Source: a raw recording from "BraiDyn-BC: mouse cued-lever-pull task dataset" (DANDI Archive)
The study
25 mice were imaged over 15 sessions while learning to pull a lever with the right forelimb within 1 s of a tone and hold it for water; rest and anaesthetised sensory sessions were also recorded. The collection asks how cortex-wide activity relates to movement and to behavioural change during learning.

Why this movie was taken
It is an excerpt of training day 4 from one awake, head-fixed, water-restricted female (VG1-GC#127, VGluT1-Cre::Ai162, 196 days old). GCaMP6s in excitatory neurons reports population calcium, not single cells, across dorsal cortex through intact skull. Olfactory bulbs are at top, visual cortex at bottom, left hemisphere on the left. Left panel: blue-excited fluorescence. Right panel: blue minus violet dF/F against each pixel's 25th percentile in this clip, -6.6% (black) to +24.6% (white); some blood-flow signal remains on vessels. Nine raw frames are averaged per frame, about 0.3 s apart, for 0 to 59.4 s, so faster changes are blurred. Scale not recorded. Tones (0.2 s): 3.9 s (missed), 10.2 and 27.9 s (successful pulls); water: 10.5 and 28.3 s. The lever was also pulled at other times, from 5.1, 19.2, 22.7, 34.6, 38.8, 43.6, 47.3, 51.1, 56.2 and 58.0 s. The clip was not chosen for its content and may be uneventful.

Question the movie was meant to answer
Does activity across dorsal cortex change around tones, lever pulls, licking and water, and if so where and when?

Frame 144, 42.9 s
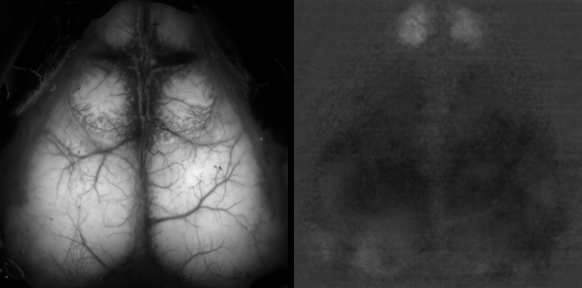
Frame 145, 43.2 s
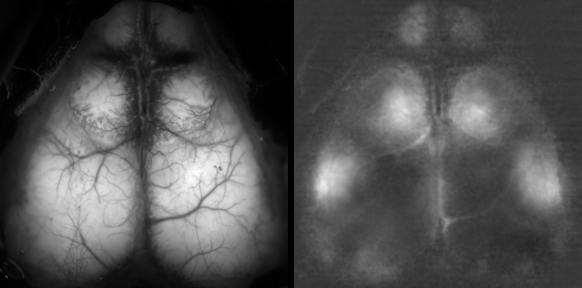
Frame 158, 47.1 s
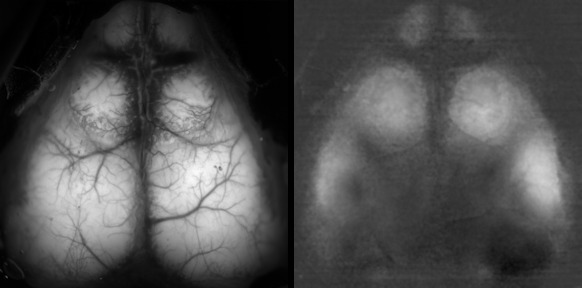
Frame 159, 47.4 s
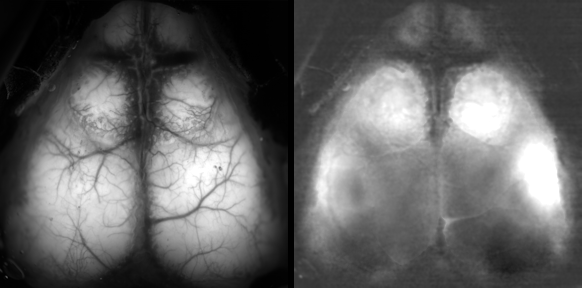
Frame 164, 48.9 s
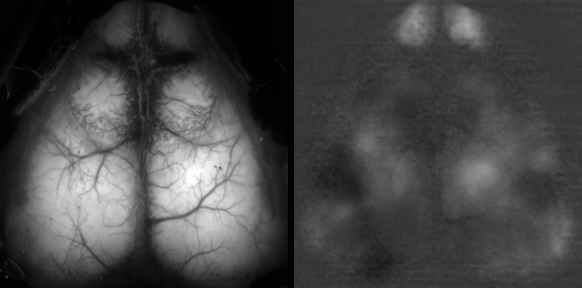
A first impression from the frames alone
The burst network looks like the negative of the licking network. Seen: in bursts the bright frontal focus lies on or next to the medial frontal patch that stays dim in licking waves. The bright far-lateral focus also overlaps, or sits just in front of, a compact patch that is dim in those waves (by-eye comparison). The clearest reversal is from 43.2 to 44.1 s. Known: this mouse's left far-lateral site responded to right whisker stimulation. Inference: linked whisker motor and whisker sensory areas may alternate with orofacial and limb areas, so whisking and licking could use mutually exclusive cortical states. The notes describe both parts but do not join them. Caveat: after a burst, the dim patch could be blood absorption.

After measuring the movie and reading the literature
Frontal-whisker burst opens some licking bouts, not opposes them
Two spots of mouse cortex that stay relatively dim during licking and lever pulling light up in brief bursts, but in this clip three of four bursts came just as a licking bout began and two of four came with the movement areas also active, so strict either-or states are not supported.

Tests that could not be run, or failed, come first. There is no whisker or tongue video here, so whisking is inferred. The overlap test was not significant: burst masks cover the dimmest tenth of the lick maps about three times more than expected, but against shifted masks p = 0.07-0.09. On day 3 of the same mouse, burst timing to licks was 2 of 3 episodes, p = 0.136.

What is seen. At 43.2 s four foci reach 16-19 %, and in most cited licking frames a medial frontal and a far-lateral patch are dimmer than their surroundings. Far-lateral dip and burst focus coincide within about 10 pixels; the frontal dip is about 11 pixels posterior-medial. The dip does not need a recent burst and is present in the blue channel alone, so blood is unlikely.

The 'negative' reading fails as stated. Burst and lick maps mostly correlate positively, and dim patches rise 3-4 % during licking against about 10 % for the limb and orofacial strip: they gain less. Three of four bursts begin with a licking bout (p = 0.015), and in two of four (47.4, 57.9 s) foci and strip are high together. Against my reading: in the other two (8.4, 43.2 s) the strip is low while the foci are high; 8.4 s has no lick; nine of twelve lick onsets have no burst. Nine-frame averaging and slow GCaMP6s could create apparent joint activity, so alternation faster than 0.3 s is not excluded.

I favour a transient that opens some bouts and gives way to sustained limb and orofacial activity (about 60 %). A startle or arousal twitch that sometimes precedes licking is a serious rival (25 %). The frontal patch rises at lick onset above circular shifts in three of four other awake movies, and dips later in two of four. The full four-focus pattern in mouse #109 was judged only by eye. In #109, the one mouse where pulls without licks could be separated, the frontal dip is deeper in pulls without licks (-1.75) than in licks without pulls (-0.49), so it is not specific to licking. This separation is confounded with time in the bout, since pulls followed licks.

The source paper already reports secondary motor cortex quickly returning to baseline while primary motor, limb and nose areas stay raised after a pull. Whisker motor cortex is known to signal movement initiation, and licking bouts to include whisker and limb movement. Left as possibly new is only the far-lateral partner of the onset transient, counted in three of twelve lick onsets in one clip. The deciding test is whisker and tongue video aligned to burst masks across sessions, with pulls lacking licks as controls.

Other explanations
1. Arousal or startle twitch, sometimes followed by licking, about 25 %. For: bursts without licks (8.4 s; 17.7 s on day 3); by eye in mouse #109 they follow missed tones. Against: 3 of 4 bursts here at lick onset, none tone-locked. Needs face video.
2. Mutually exclusive whisking and licking states (first reader), about 10 %. For: local overlap about 3-fold; at 8.4 and 43.2 s foci are high while the strip is low, then they swap; dim patches correlate weakly negatively with the strip after mean subtraction (-0.32, -0.24; day 3 -0.26, -0.03). Against: burst regions correlate positively with the strip (+0.32, +0.23; day 3 +0.17, +0.24); joint activity in 2 of 4 bursts; dips above rest; dip stronger in pulls without licks in #109. Joint activity could partly be 0.3 s averaging and slow GCaMP6s decay, so alternation faster than about 0.3 s is not excluded.
3. Post-burst blood absorption, about 3 %. Against: dip without recent burst and in blue alone. Violet was only reconstructed from 8-bit panels.
4. Chance overlap of large blobs, about 2 % as a full account; the spatial p of 0.07-0.09 leaves it open for the overlap itself.

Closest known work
Nearest, PMC12307678 (opened): same dataset, MOs transient and limb/nose areas sustained around a pull. Left over: a far-lateral, possibly barrel, partner of that transient, and its occurrence at 3 of 12 lick onsets.
PMC8285666 (opened, passages): whisker areas activate, orofacial cortex briefly decreases, then motor, orofacial and limb areas rise toward licking. Differs: whisker-evoked, trained, before the lick.
PMC5196025 (opened, passages): whisker motor cortex signals whisking initiation; L2/3 remains suppressed and L5 returns to baseline in continued whisking. Differs: no licking contrast, electrophysiology.
PMC6859494 (opened, passages): separate whisker and jaw frontal sites; wM1 inactivation leaves hit rates unchanged. No alternation claim.
PMC7332290 (opened, passages): licking bouts accompanied by limb, orofacial and whisker movement; argues against exclusivity.
PMC13326863 (opened, passages): spontaneous and tone-evoked whisker/body twitches; fits rival 1, auditory cortex only.
PMC10860602 (title and abstract only): inputs behind whisking-related wS1 activity.

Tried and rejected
Whole-map negative. Spatial-shift nulls, corrected and blue-only: not significant, p = 0.07-0.09. Post-burst dependence and reconstructed violet. Drift, repeated frames, clipping (0.05 % of pixels clipped, but the 47.4-58.2 s peaks reach the 24.6 % ceiling, so those values are lower bounds). Onset-above-late comparison (12/12 here; 11/12, 5/8, 6/6, 9/13 elsewhere) proved weak, because a later dip makes it nearly automatic; replaced by circular shifts. Typical lick onset has no burst: median index 0.3 here against 0.8 in random windows. Literature searches 9, 10, 22, 23, 24, 28, 29, 34 found no report of burst and lick maps as negatives.
NOT RUN: whisker and tongue video, other sessions, raw violet traces, 30 Hz frames; none are available here.
PROCESSING: 9-frame averaging and GCaMP6s decay can merge a burst with the following strip activity, so order below 0.3 s and joint activity are uncertain. 25th-percentile baselines and local-contrast subtraction make 'dim' relative; raw absolute levels are positive. Blue-only data show the dip too. A 60 s excerpt gives four bursts only.

